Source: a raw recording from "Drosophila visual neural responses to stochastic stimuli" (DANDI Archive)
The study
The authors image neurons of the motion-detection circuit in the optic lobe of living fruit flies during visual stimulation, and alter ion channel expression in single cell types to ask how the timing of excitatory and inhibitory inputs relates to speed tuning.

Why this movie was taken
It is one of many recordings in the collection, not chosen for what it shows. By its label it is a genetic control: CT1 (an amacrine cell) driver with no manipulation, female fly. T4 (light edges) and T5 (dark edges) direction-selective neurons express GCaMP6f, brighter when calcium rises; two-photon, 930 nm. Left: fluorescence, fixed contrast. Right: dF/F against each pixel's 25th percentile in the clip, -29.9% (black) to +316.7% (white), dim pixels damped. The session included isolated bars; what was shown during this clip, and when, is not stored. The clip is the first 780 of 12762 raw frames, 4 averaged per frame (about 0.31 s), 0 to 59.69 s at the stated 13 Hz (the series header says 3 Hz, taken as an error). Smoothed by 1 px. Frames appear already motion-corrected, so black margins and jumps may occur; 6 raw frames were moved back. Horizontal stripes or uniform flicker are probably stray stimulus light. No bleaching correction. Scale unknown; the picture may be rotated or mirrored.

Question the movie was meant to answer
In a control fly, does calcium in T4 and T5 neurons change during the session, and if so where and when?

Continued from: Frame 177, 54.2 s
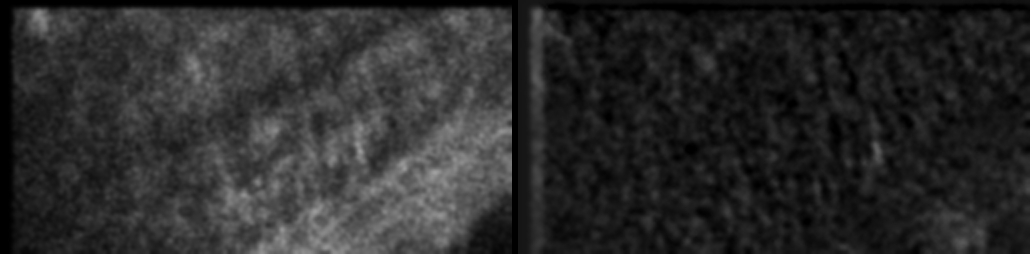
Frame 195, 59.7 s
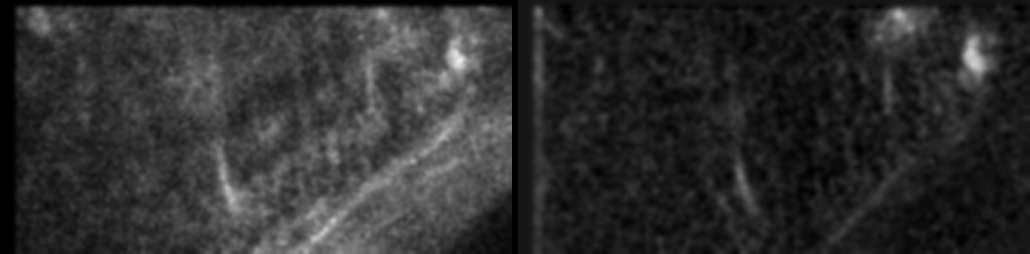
T4/T5 cells become active again after a quiet spell, and calcium now rises in tract, axon and terminal together. The neuropil is at baseline by 56.9 s. A short neurite appears at 57.2 s, the central patch above it at 57.5 s and, by 57.8 s, a string of separate swellings nearer the band, probably varicosities. By 58.8 s the swellings are gone and the patch has weakened.

From 59.1 s a compact terminal above the band rises, strongly active by 59.7 s, along with a patch at the upper edge that has a thin neurite below it. These are the sites that were up at 11.1 to 11.4 s, just before the first travelling response, about 48 s earlier. Other flies also become active at about 58 to 59 s, so a repeating stimulus is probably responsible. A single strand of the band brightens and bends toward the terminal, probably its axon. A similar strand showed faintly at 56.0 s with no active terminal, however, so focus may contribute. The short neurite also outlasts its patch, so it may be partly refocused.

Across the clip, the main calcium responses are brief sequences that recur at times shared with other flies. They are probably evoked, although no stimulus record can confirm it.

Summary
T4 and T5 neurons compute motion direction by combining excitation with inhibition, partly from CT1, that arrives at different times from neighbouring columns. Depolarisation opens calcium channels, so GCaMP6f brightens where a cell is active. Here the main calcium responses were brief sequences, each passing from arbor to arbor in about 1 to 3 s through otherwise mostly quiet neuropil. Two ran toward the fibrous band, at 11.7 to 13.2 s and 24.0 to 25.2 s. Two ran the opposite way, at 32.6 to 34.8 s and 44.3 to 47.1 s, the third being the largest. Within each direction, the second sequence repeated much of the first about 12.3 s later. Other responses stayed in place: one arbor at 27.1 s, a pair from 34.8 to 36.0 s, and axons with terminals at 36.3 to 40 s. After about seven quiet seconds, cells became active from 57.2 s. The order and reversal are what columns excited in turn by a moving bar would produce. Tissue movement adds fine lines and may alter faint strands, but the neuropil kept its fine structure during the sequences.

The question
Yes. Calcium in T4/T5 neurites changes in this control fly, and the main changes are probably evoked. They occur in clustered terminals and neurites between the fibrous band and the upper edge, while most of the band stays flat. Intense sites, such as those at 12.0, 34.2 and 45.8 s, are bright in raw fluorescence too, and they decay at a pace GCaMP6f can follow. Four other flies from bar-stimulus sessions are active at about the same times, near 12, 24 to 26, 34, 46 and 58 to 59 s, far more closely than chance predicts. The responses at 27.1 s and 36 to 40 s are not consistently shared, so they may be spontaneous or depend on where those cells look. The movie cannot separate T4 from T5 or confirm the stimulus, because its record is missing. Nor can one clip reveal CT1's contribution: flies with altered channels respond at similar times.

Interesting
First, the opposite sequences use partly different tissue. At the same position along the band, the brightest neurites lie roughly one and a half to two times as far from it when activity runs away from the band as when it runs toward it. Adjacent lobula plate layers are tuned to opposite directions (PMC5582866), so two subtypes could explain this. Confidence is moderate for the offset and low to moderate for the layers. Bars moved in known directions, with subtype-specific drivers, would test it.

Second, the same sites return. The terminal above the band and the upper-edge patch are up at 11.1 to 11.4 s and again at 59.1 to 59.7 s, about 48 s apart, suggesting that the stimulus protocol starts to repeat. I am fairly confident of the sites and timing, less so of the protocol. The rest of the recording, aligned to the stimulus log, would settle it.

Third, axons brighten with their terminals, most clearly at 36.6 to 39.4 s and again at 59.7 s, suggesting that calcium also rises along the axon. Confidence is low to moderate, because a similar strand showed at 56.0 s without an active terminal. Sparse labelling with fast volumetric imaging and a calcium-insensitive marker would separate axonal calcium from focus.

